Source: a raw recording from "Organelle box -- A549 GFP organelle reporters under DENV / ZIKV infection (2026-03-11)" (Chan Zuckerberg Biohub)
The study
Live A549 human lung adenocarcinoma cells, each well carrying one GFP-tagged organelle marker, were imaged in 3D every 6 h on a spinning-disk confocal, either uninfected (two replicate wells) or infected with Dengue or Zika virus. The collection lets organelle reporters and cell appearance be compared across these conditions.

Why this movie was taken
It is one of nine fields from the Zika well (D1) for this marker; it was not chosen for what it shows. Left: GFP-tagged MAP1LC3B, a marker for autophagosomes, as a maximum projection that may not span the cells' whole depth, shown with gamma 0.7; the brightest parts can saturate. Right: label-free phase of the same field, one plane, reconstructed from brightfield. Scale 0.353 µm per pixel. Only 4 frames, at 0, 6, 12 and 18 h after the first frame; filming began a few hours after virus was added (exact delay and dose not given). No channel reports which cells are infected. Cells can move, divide or detach unseen between frames. Contrast is fixed across the set; bleaching, drift and focus are uncorrected. Fields of one well may overlap and are not independent replicates.

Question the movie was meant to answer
In a well given Zika virus, do the MAP1LC3B signal, its distribution, or the shape and number of cells change over 18 h, and how does this compare with uninfected and Dengue wells?

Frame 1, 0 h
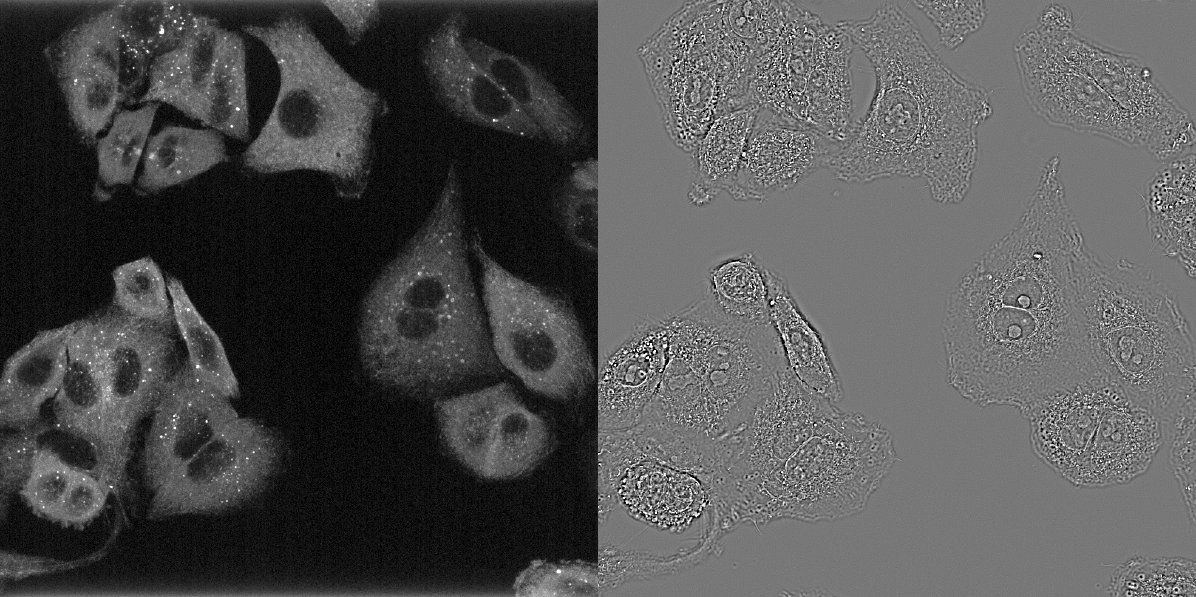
These A549 lung epithelial cells carry LC3B, a small ubiquitin-like protein, tagged with GFP. Most LC3B is normally soluble; when autophagy starts, the cell couples some of it to phosphatidylethanolamine on a growing autophagosome membrane, where it helps gather cargo and appears as a punctum. Fusion with lysosomes then degrades the LC3B trapped inside. A snapshot of puncta therefore reflects the balance between formation and clearance, and not flux itself.

Zika virus builds its replication sites on ER membranes, and in other cell systems flaviviruses both exploit autophagy and cut parts of it, such as the ER-phagy receptor FAM134B [PMC13392929]. The experiment asks whether LC3B or cell health shifts as infection could be progressing.

For now the cells look like a spread, adherent population at moderate basal autophagy. They lie in loose islands with open substrate between them, and phase shows flat margins, granular cytoplasm and distinct nucleoli. LC3B is mostly diffuse in the cytoplasm and lower in the nuclei, with scattered puncta. Their number varies: some cells have many, the broad cell beside the upper island has few, and one in that island has coarse puncta in dim cytoplasm. Several nuclei lie in pairs, either in one binucleate cell or in closely apposed sisters. Virus was added hours earlier, so this is not a pre-infection baseline, and no cell can be called infected.

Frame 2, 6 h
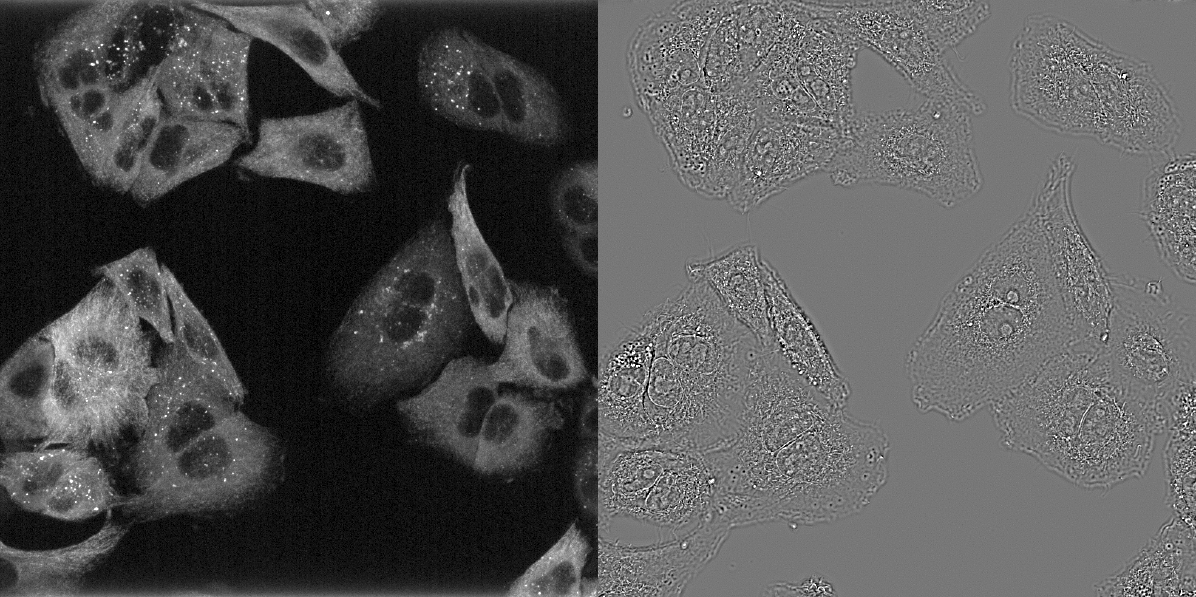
The population is still healthy and motile at 6 h: cells remain attached and reorganise, with no clear loss or rounding. In the lower island a compact pair of nuclei has flattened out in cytoplasm that gained puncta. A phase line runs between these nuclei and between a pair in the right-hand group, so they may belong to recently divided sisters. The large two-nucleus cell shows a similar line, however, so nuclei pressed together in one cell can look the same.

LC3B shifts cell by cell. In the lower island, a cell with two nuclei and no visible boundary between them had diffuse LC3B and puncta at 0 h. Its place is now about 1.6 times brighter and finely fibrous, and phase still shows two nuclei there, while its neighbour stays dim. LC3 was first found as a microtubule-associated protein, so the tag may be decorating microtubules; more reporter or a shift in the imaged depth could contribute. Uninfected cells in a matched well also include fibrous, bright ones, so this texture does not point to the virus. In the large two-nucleus cell on the right, diffuse signal has fallen by about a quarter and puncta gather around the nuclei, perhaps through transport toward the lysosome-rich centre. These divergent responses give no common viral signature.

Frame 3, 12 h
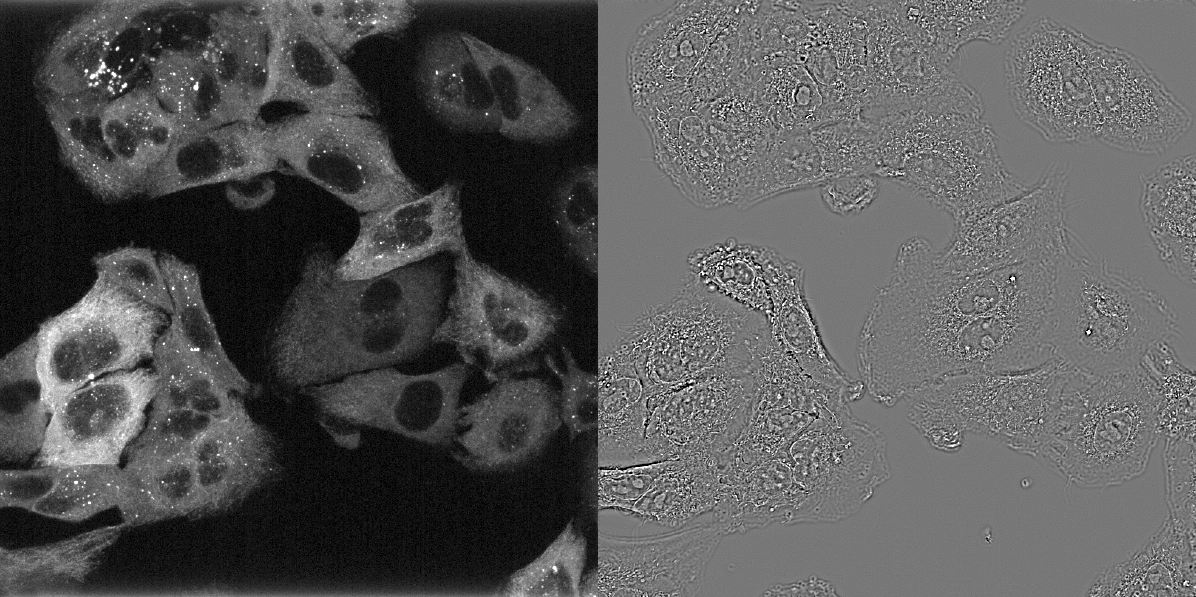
The population is still growing and moving, with no obvious cell loss, and cells cover more of the substrate. In the lower island, two similarly bright cells now lie where one bright, fibrous area held two nuclei. A cleft with a bright spot on it crosses most of the width between them. Each has one nucleus about twice the area of either earlier nucleus, so a binucleate cell may have divided on a shared spindle into two mononucleate daughters that inherited the reporter; bronchial epithelial binucleate cells can divide this way [PMC5355243]. The spot may be a midbody remnant. Mitosis fell between frames, and two neighbours drawing apart and flattening would look similar. In the right-hand group, the paired nuclei now sit in separate cells, supporting the sister-cell reading.

Autophagy still diverges cell by cell. In the upper island, puncta have become coarser and brighter and have clustered, probably as autophagosomes or autolysosomes accumulate through more formation or slower clearance. The large two-nucleus cell has lost most of its perinuclear puncta, consistent with lysosomal clearance, or with puncta leaving the imaged depth.

Nuclear outlines in the broad cell of the lower island rise from two to about five, and an upper-island cell with a bright margin also holds several dark compartments, perhaps from division, overlap or abnormal mitosis. The cell at the tip of the lower island looks coarsely granular in phase but keeps its nuclear outline and LC3B. None of this identifies infection.

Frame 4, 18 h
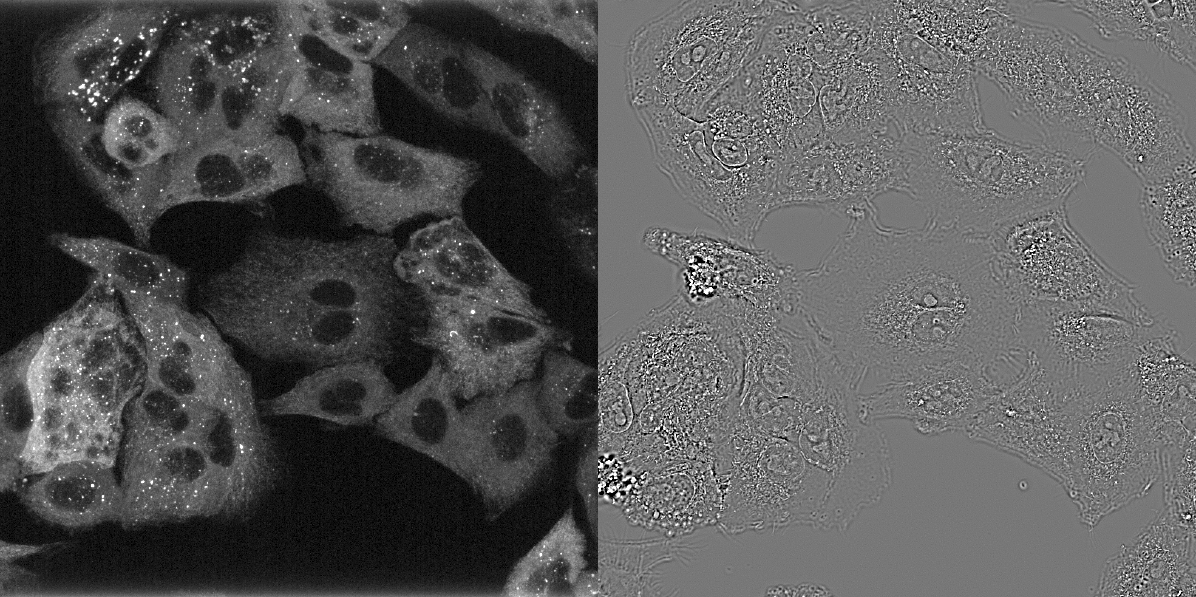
Possible stress now appears in a few cells, while the rest keep spreading and migrating. In the lower island, the two bright sisters can no longer be told apart: the cleft has gone, and LC3B forms a coarse mesh with many puncta and dark pockets. These may be vacuoles or lobed nuclei, with cytoplasm that phase shows as coarsely granular. The sisters may have fused, or one may overlie the other. In the upper island, the cell that already held several dark compartments has become compact and round with brighter LC3B. Phase shows a ringed nucleus with nucleoli at one compartment, so at least some are probably nuclei or nuclear lobes. A cell on the right is also mottled. Zika induces ER-derived vacuoles in other cell types [PMC6971992], but multinucleation, mitotic failure or unrelated stress could look similar.

Highly refractile granules appear at the tip of the lower island and beside it at the field edge. They probably mark debris or a dying cell, although cells next to both clusters keep LC3B and a nuclear outline.

The broad lower-island cell has gained puncta. The large two-nucleus cell, which had lost most of its own by 12 h, has regained a scatter of small ones beside its nuclei as it spreads toward that island. Across the field, bright puncta are now about 1.8 times as dense over cell area as at 0 h, mostly in the two islands. Autophagosome load remains cell-specific, and infection stays unproven.

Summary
LC3B moves between a soluble pool and autophagosome membranes, so puncta show formation minus lysosomal clearance, not flux. At 0 h these A549 cells formed spread islands with mostly diffuse LC3B and variable numbers of puncta. By 6 h one lower-island area had brightened and looked fibrous, while the large two-nucleus cell had lost diffuse signal and gathered puncta around its nuclei. By 12 h most of those puncta were gone, coarse puncta were brighter in the upper island, and the bright area appeared as two cells with one large nucleus each, perhaps daughters. By 18 h those cells were indistinguishable within one coarse, pocketed mesh, a compact upper-island cell had rounded, and small puncta had partly returned in the two-nucleus cell. Phase shows a coarsely granular cell at the tip of the lower island at 12 h, then refractile granules there and at the field edge at 18 h; these suggest local stress or debris, although LC3B persists in neighbouring cells. Most cells stayed attached and kept migrating, narrowing the gaps between islands. Autophagosome load varied from cell to cell throughout.

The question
This movie answers it partly. Diffuse LC3B shows no uniform rise or fall, but bright puncta increase from about 80 to 200 in the field, about 1.8-fold per cell-covered area, mainly in the two islands. Distribution and cell shape change too: puncta gather and disperse in the two-nucleus cell (0, 6, 12 h), coarsen in the upper island (12, 18 h), and LC3B becomes fibrous and then mesh-like in the lower island (6–18 h). Cell number shows no obvious loss and cell cover grows from about 38% to 53%; division is likely, but cells cross the field edge and no mitosis was caught. By the same measure, bright-puncta density changed about 1.3-fold in a second Zika field, 0.4-, 0.7- and 1.4-fold in three uninfected fields, and 0.9-fold in one Dengue field. The rise is thus largest here, but it overlaps the controls in part and rests on a few fields and one Zika well. Fibrous LC3B and lobed or multiple nuclei also occur in uninfected cells. Infection was not marked, so nothing here can be attributed to Zika. Little cell loss is not evidence against infection: in another A549 study Zika damage became detectable only around 24 h after infection [PMC9431523].

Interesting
1. Multiple or lobed nuclei may arise from failed cytokinesis or abnormal mitosis. The broad lower-island cell shows two nuclear outlines at 0 and 6 h and about five at 12 and 18 h, while the bright binucleate cell apparently gave two cells with single nuclei of about twice the area. Confidence is moderate that outlines multiplied, low for the cause, because cells may overlap and uninfected cells look similar. Test with DNA and membrane labels, imaging every 10 minutes, and viral-antigen staining.

2. Fibrous LC3B at 6 h may reflect binding to microtubules, favoured by high reporter expression, and the 18 h mesh may be cytoplasm displaced by vacuoles or nuclear lobes. Confidence is low to moderate. Test with tubulin, DNA and ER labels, a lipidation-deficient LC3B (G120A), and nocodazole.

3. Autophagosome turnover seems to differ between neighbours: the two-nucleus cell lost most perinuclear puncta between 6 and 12 h and regained small ones by 18 h, while an upper-island cell kept coarse ones to 18 h. Unequal lysosomal clearance could explain this, but so could imaging depth or new formation. Confidence is low. Test with a tandem mCherry-GFP-LC3B reporter, a lysosome marker and bafilomycin, in both uninfected and infected cells.

